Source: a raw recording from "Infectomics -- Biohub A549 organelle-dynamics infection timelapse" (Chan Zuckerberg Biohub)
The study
Live human lung adenocarcinoma A549 cells carrying a fluorescent organelle reporter are imaged in 3D over time on a combined label-free and light-sheet microscope (Mantis), either uninfected or infected with virus. With this marker the record lists uninfected control and dengue virus (MOI 5) wells.

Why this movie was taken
It is one of 12 uninfected control fields (wells B1 and B4), a baseline for comparison with the dengue wells; nobody chose it for what it shows. No virus or vehicle was added. Top panel: fluorescence, green = TOMM20 (mitochondria). A viral sensor (magenta) is listed, but this well shows only background there, so its cells appear to lack it. Bottom panel: label-free phase of the same field, one plane. There are 33 frames, 28.3 min apart, from 3.5 to 18.58 h after the other wells were infected; 0.178 µm per pixel. Fluorescence is a projection that may not span the full cell depth, shown at gamma 0.7 with fixed contrast; the brightest parts can saturate. Bleaching, drift and focus are uncorrected. Other fields of this well may overlap this one.

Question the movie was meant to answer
How do the mitochondria and the overall appearance of uninfected A549 cells behave over about 15 h, as a reference for infected cells?

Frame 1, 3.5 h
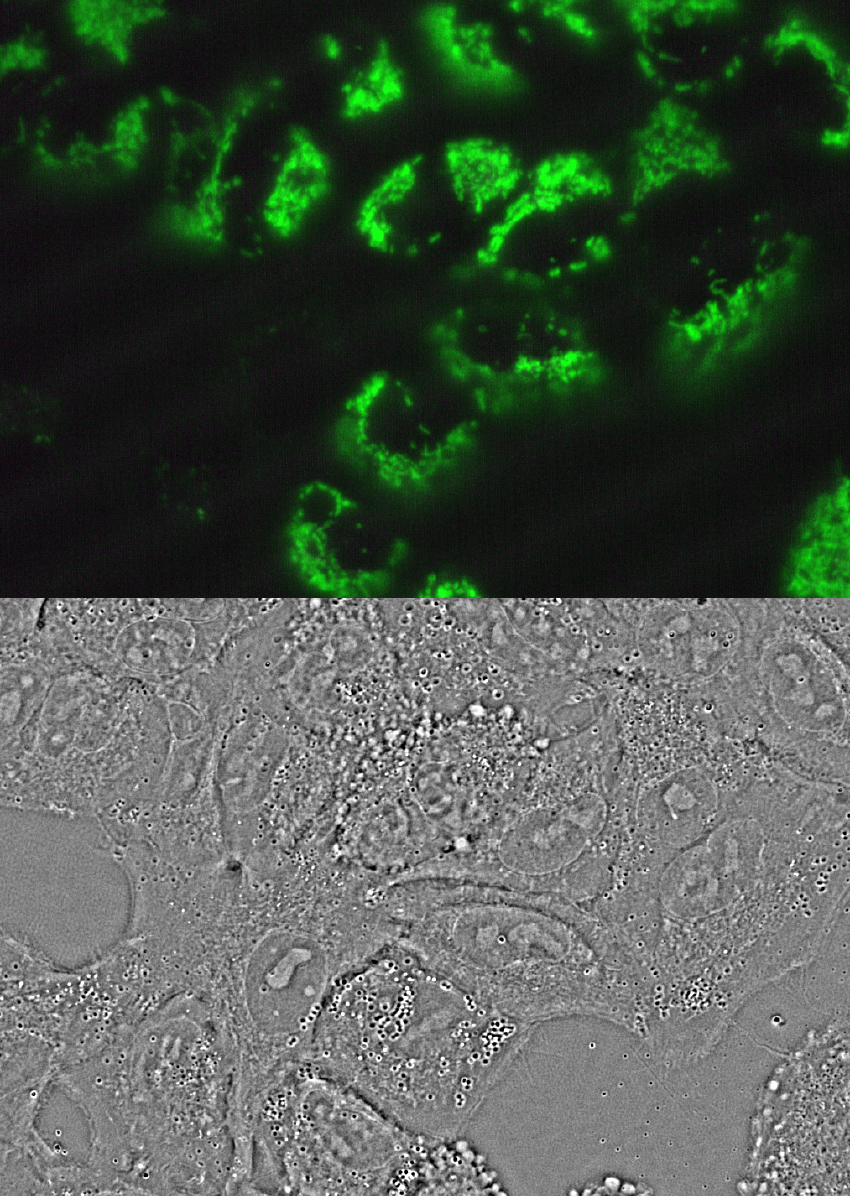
These are A549 cells, a lung adenocarcinoma line with some alveolar type II character, growing as a nearly confluent sheet. TOMM20 is a receptor of the outer-membrane translocase that brings nuclear-encoded proteins into mitochondria, so its tag reports where mitochondria lie and how they are shaped, not their membrane potential or respiration. Mitochondria normally move along microtubules and keep fusing and dividing, a balance that dengue is known from other work to disturb. With no virus here, the field shows how far that balance drifts by itself.

At 3.5 h the cells look healthy and mostly in interphase: flat, spread, with smooth oval nuclei and prominent nucleoli. Their mitochondria gather around the nucleus, often as a crescent on one side, probably near the microtubule-organizing centre; short rods and dots lie outside the dense masses, where individual organelles cannot be resolved. Several spread cells at the left carry almost no TOMM20 signal, which could mean weak reporter expression or mitochondria outside the projected depth. Many cells hold refractile granules, probably lipid droplets or lamellar-body-like vesicles, densest in a thicker central group. Cell-free gaps remain, and fine processes reach into the largest, leaving room to spread or migrate.

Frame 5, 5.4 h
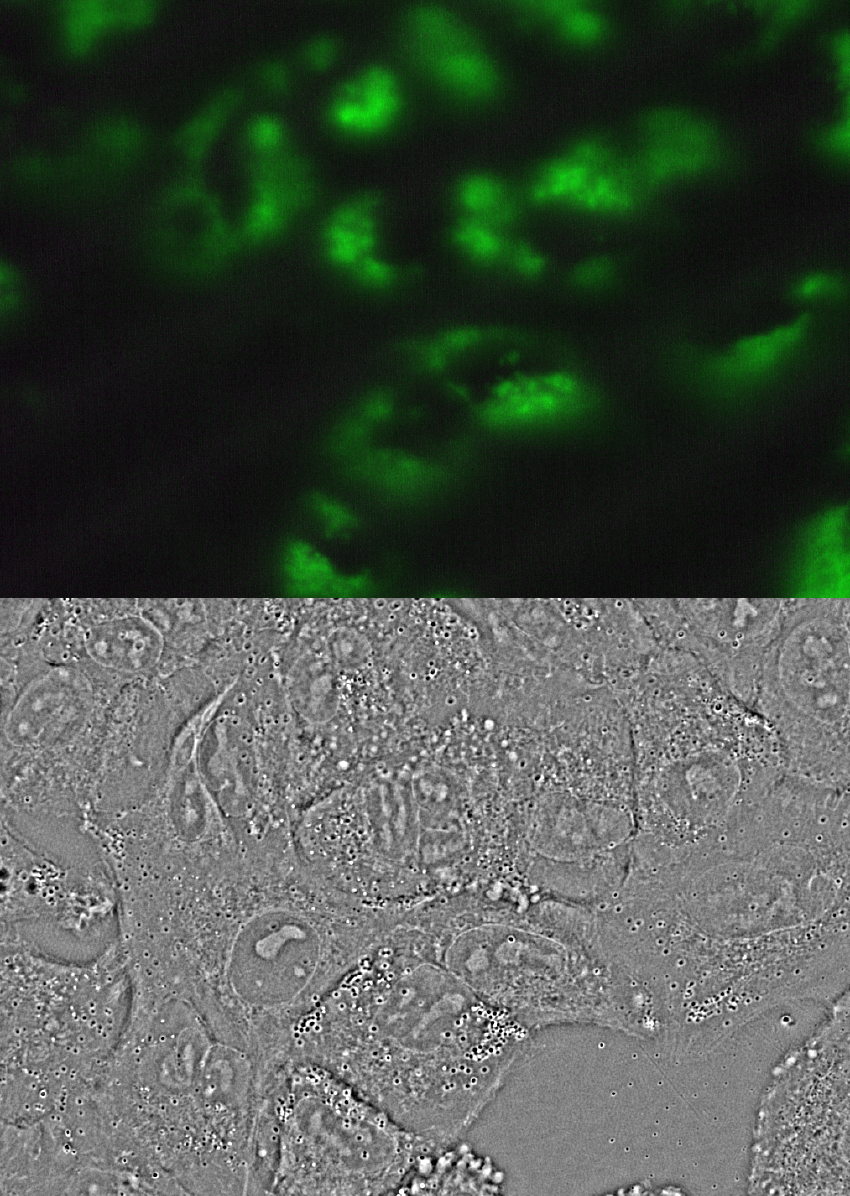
The sheet is slowly rearranging: cells spread, slide past one another and move into free space while their mitochondria stay anchored around the nucleus. A granule-rich cell pushes into the left-hand gap late in the interval, with TOMM20 signal arriving beside it, and a small gap below has closed. The largest gap barely changes, so closure is local. The thick central group flattens, its refractile granules thin out along the top and its nuclei become clearer, probably as cells spread on the substrate. Its lower edge advances to the overlapping margin just beneath it, where granules now collect.

Up to 4.9 h, the rods and dots within each perinuclear mass rearrange between frames, yet most crescents keep their side of the nucleus. Fusion, division and transport along microtubules could all contribute, but individual organelles cannot be followed at this spacing. The smooth mitochondria at 5.4 h reflect lost fluorescence focus, not swelling or fusion: all cells blur together within one frame, while nuclei and nucleoli look normal in phase. No cell visibly divides or dies.

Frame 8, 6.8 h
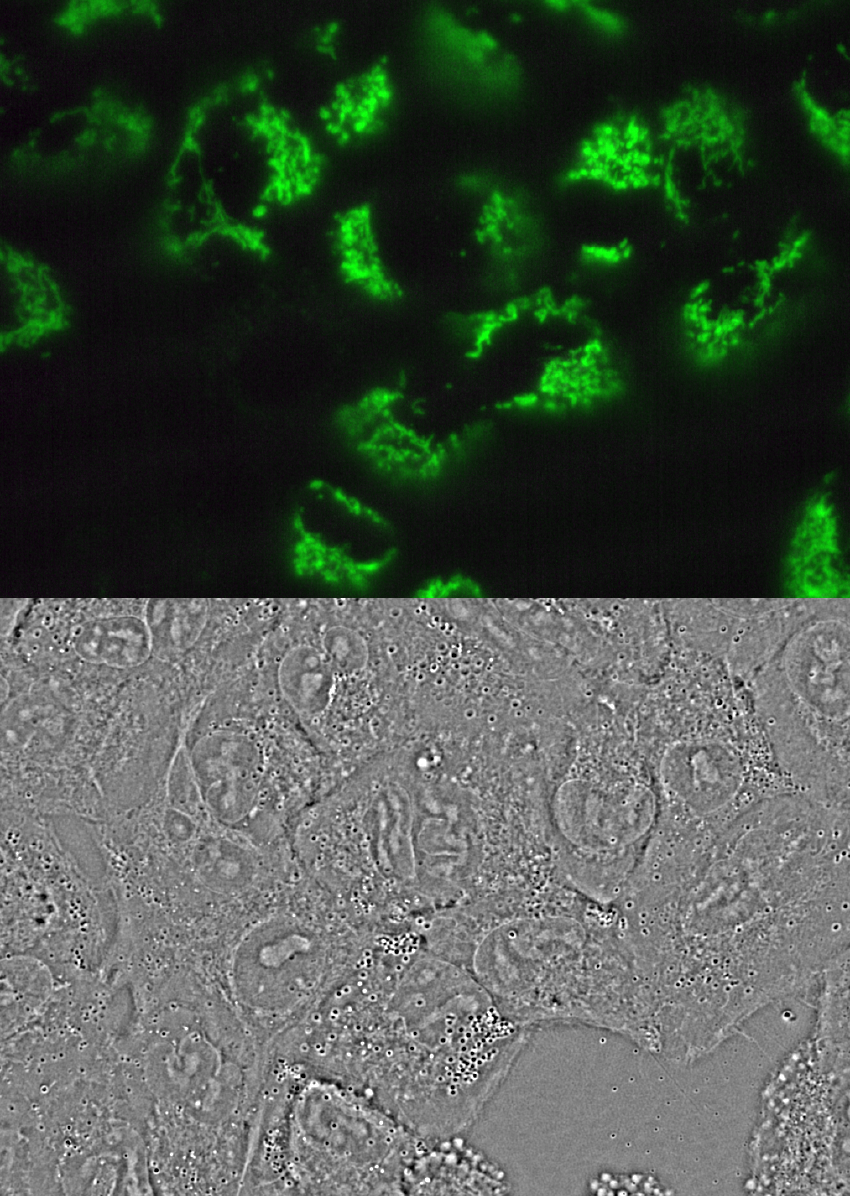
The sheet keeps spreading and shifting while mitochondria stay as discrete rods and dots massed beside the nuclei. These return in all cells together by 5.9 h, supporting the earlier reading of focus loss. Their thicker, denser look at 6.3 and 6.8 h could likewise come from a shift in focal depth, so it does not show biogenesis.

The granule-rich cell at the left spreads further, leaving only a narrow slit of its gap, and its mitochondria open into a loose network, probably as the cytoplasm flattens. The central group also thins: many refractile granules along its margins scatter, and the nucleus on its right becomes clearly outlined. In the cell above the large gap's right side, the nucleus shifts and mitochondria reorganize from a one-sided band into a cup around it, probably as the cell reorients. Fine fibres span that border, but the gap stays open. No division or death is visible, so this remodelling is ordinary behaviour without virus.

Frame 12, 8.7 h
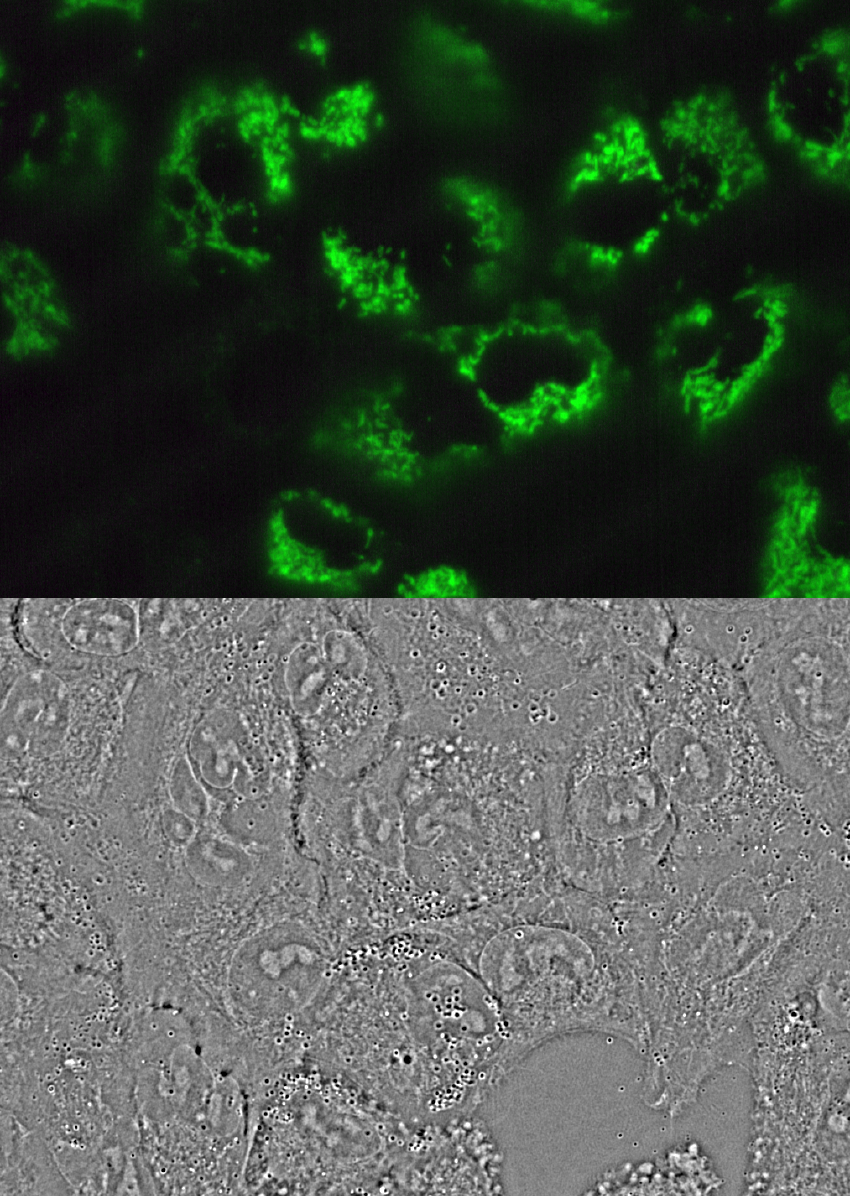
The large gap is now starting to close, mainly by cells advancing from its borders. The cell above its right side pushes a pointed protrusion down into the open space, past where only fine fibres showed before. The granule-rich cell on the right border spreads toward it, and the granular cell below occupies more of the floor. This fits actin-driven spreading and migration into free substrate, though actin is unlabelled. The last slit at the left is also gone.

Around the nucleus above the gap's left side, mitochondria change from an upper band and a dense lower-right mass to a nearly continuous ring by 7.3 h. The dense mass then extends beneath the nucleus, which hardly moves, so transport or cytoplasmic flattening probably explains this better than nuclear displacement. To its right, mitochondria consolidate into a curved band beside another nucleus. They remain short rods and dots, with no clear network collapse. No cell visibly divides or dies.

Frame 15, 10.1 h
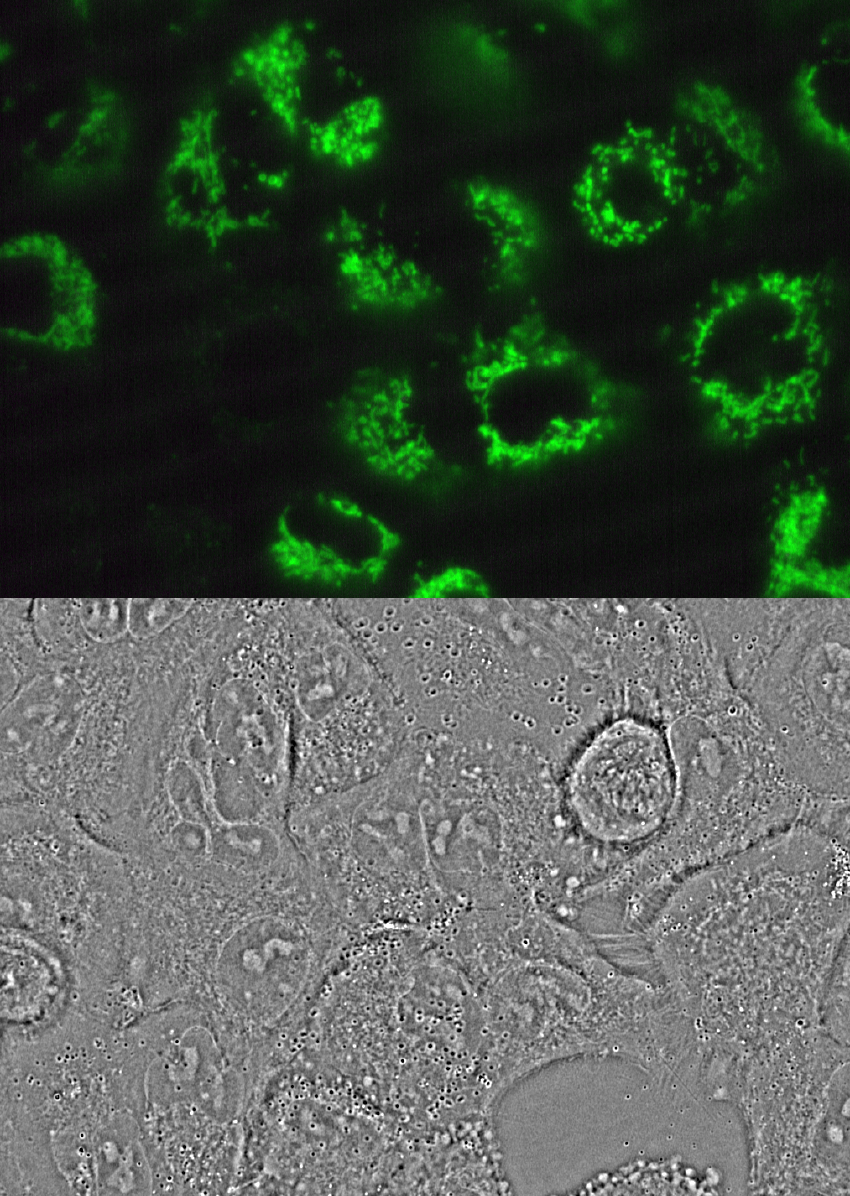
Two cells now appear to be in mitosis, the first signs of it here. At the upper right, one cell's nucleoli are clear at 8.7 and 9.2 h; by 9.6 h its interior turns granular and the cell narrows, and by 10.1 h it is rounded with a thick bright rim and no nuclear outline. This fits chromosome condensation followed by cortical stiffening. Its mitochondria change from a large cap and a small lower cluster to separate dots and short rods in a ring, consistent with the Drp1-driven mitochondrial fission known in mitotic cells [PMC8595210]; rounding also redistributes them. A second cell, cut by the left edge of the field, is rounded with a bright rim at 10.1 h. It carries almost no TOMM20 signal, so its mitochondria cannot be judged. Separation of chromosomes is not yet visible in either.

The cell above the large gap draws back from its upper neighbours, leaving fibres that are probably retraction fibres, while its mitochondria open from a partial cup into a broad ring. Its nucleus is now indistinct, but it stays spread, so mitosis is uncertain. Its pointed protrusion broadens into a sheet, then loses its tip; the gap remains open, so closure is uneven.

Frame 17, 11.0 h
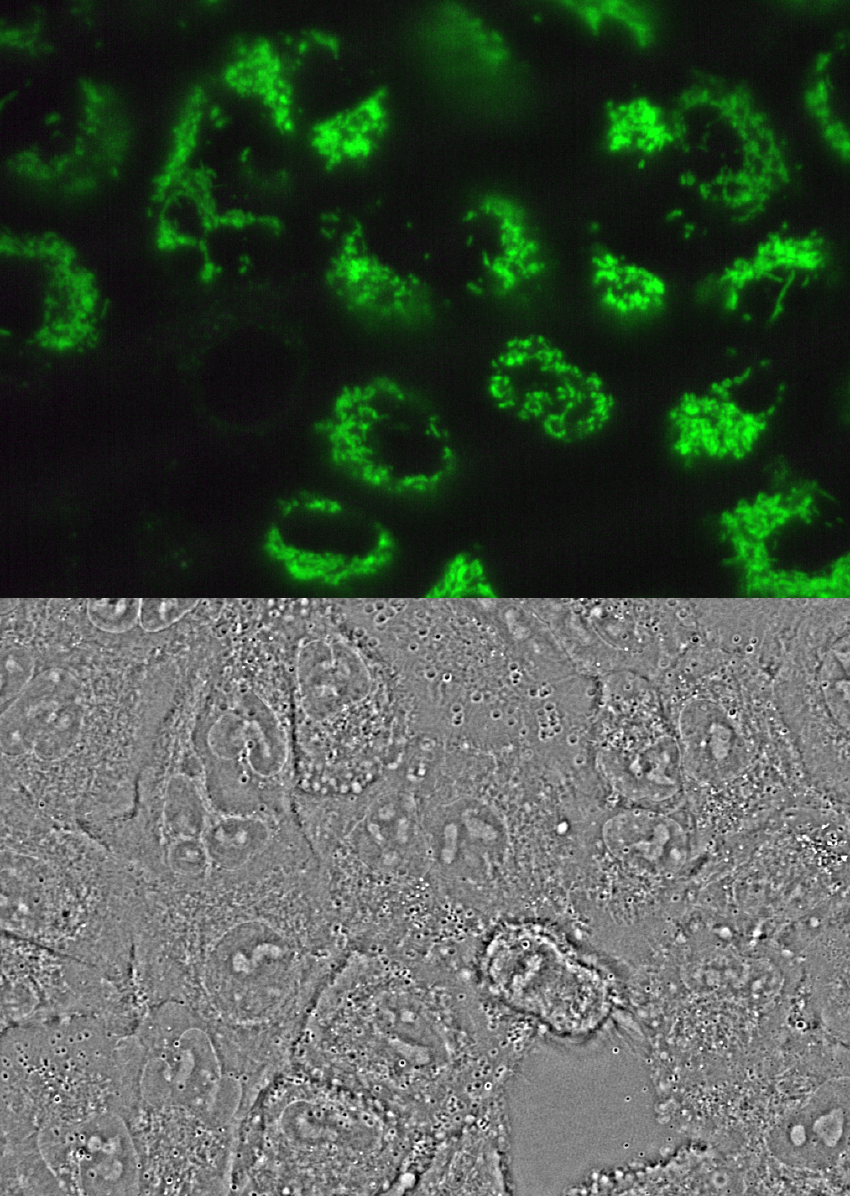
A run of mitoses now shows that this uninfected sheet is proliferating. The rounded cell at the upper right has split by 10.6 h into two daughters with a furrow between them; by 11.0 h both have flattened and have nuclei with nucleoli. The cell above the large gap, whose mitosis I called uncertain, was indeed dividing: it goes from spread to two blebbing daughters within one frame, so its retraction was mitotic. Both pairs flatten quickly, probably as adhesions re-form. The rounded cell at the left edge also spreads again by 10.6 h, with a blebbed margin, which fits mitotic exit, although no daughter pair is visible there.

TOMM20-labelled mitochondria enter all four daughters and gather beside each new nucleus. A long tubule in one fits renewed fusion, but could be an organelle that never divided.

A third cell, above the gap's left side, pulls in by 10.6 h, then contracts into a blebbing oval with fibres still attached. Its mitochondria become short dots, and a slight waist suggests anaphase or early cytokinesis. Meanwhile the gap narrows as cells advance from its right border.

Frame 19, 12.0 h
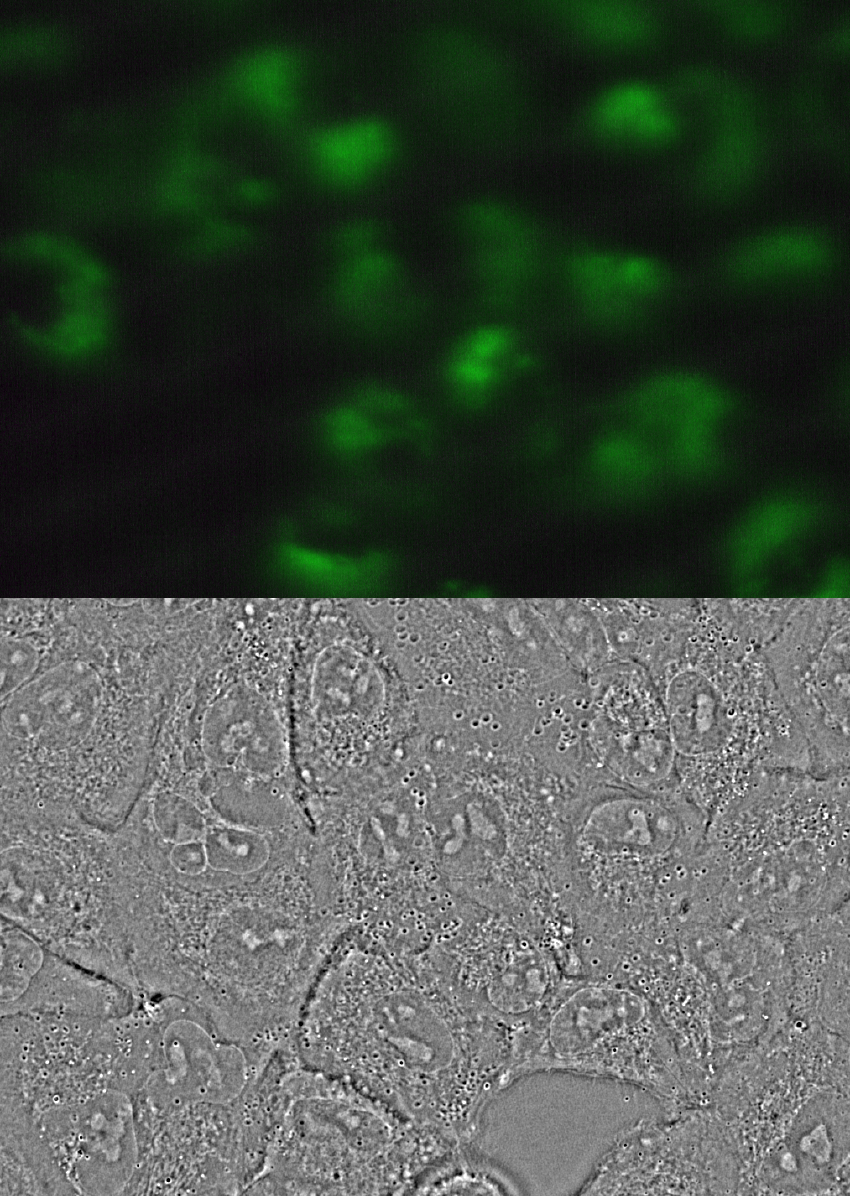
The third dividing cell completes cytokinesis, and its two daughters rejoin the sheet quickly. By 11.5 h the blebbing oval has become two flattened cells, and by 12.0 h each has an outlined nucleus with nucleoli, so nuclear envelopes and nucleoli have re-formed within about an hour. This confirms the earlier suspicion of late mitosis. At 11.5 h TOMM20-labelled mitochondria form a compact mass in the upper daughter and a triangular mass in the lower one, with a string between them and along the gap's edge. Both inherit mitochondria, though the string's owner is unclear.

The lower daughter now spans the top of the gap with a smooth, concave edge, probably under actomyosin tension. A cell at the gap's lower left retracts and rounds by 12.0 h, with a thick bright rim, probably entering mitosis; the gap is therefore reshaped more than closed. The blurred mitochondria at 12.0 h reflect focus loss across the field, not collapse.

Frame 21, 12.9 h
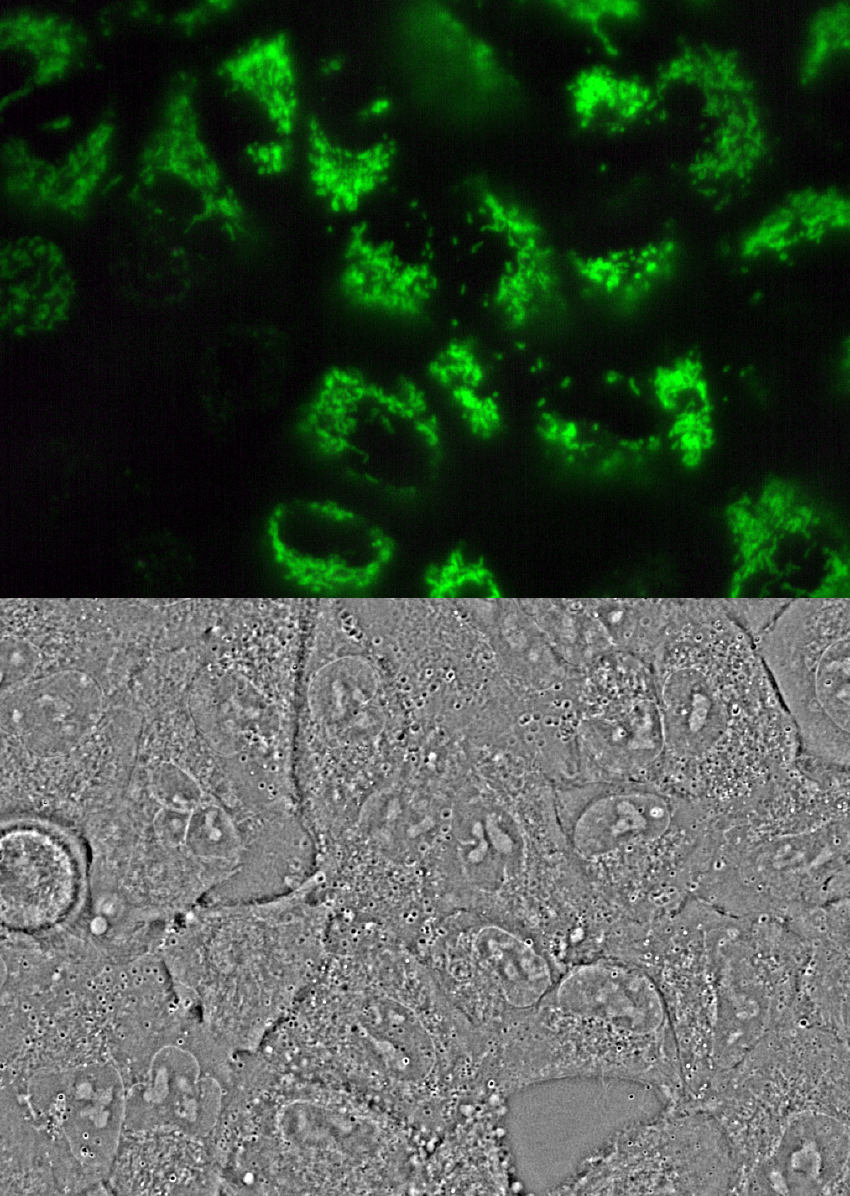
Mitosis continues, with one division in the weakly labelled area and one new entry beside it. The large weakly labelled cell loses its nuclear outline by 12.5 h, its nucleolus breaking into a cluster of small spots. By 12.9 h its faint TOMM20 signal forms two separate rings, one in each of two granular cell bodies with a bare wedge of substrate between part of their edges. This fits division within one frame interval, with no rounded stage caught, and shows that both daughters inherit mitochondria.

The cell at the left edge retracts by 12.5 h, opening a fibre-spanned slit along its margin, and by 12.9 h is a rounded ball with a thick bright rim. Its TOMM20-labelled mitochondria go from a long-stranded perinuclear crescent to short rods and tubules spread through the rounded cell, probably through combined fission and redistribution as the nuclear envelope breaks down.

The rounded cell at the large gap's lower left blebs by 12.5 h and flattens by 12.9 h, which fits mitotic exit, although no daughter pair is visible at the field's edge. As it spreads, it narrows the gap from the left. Elsewhere discrete perinuclear rods return in all cells together, supporting focus loss at 12.0 h.

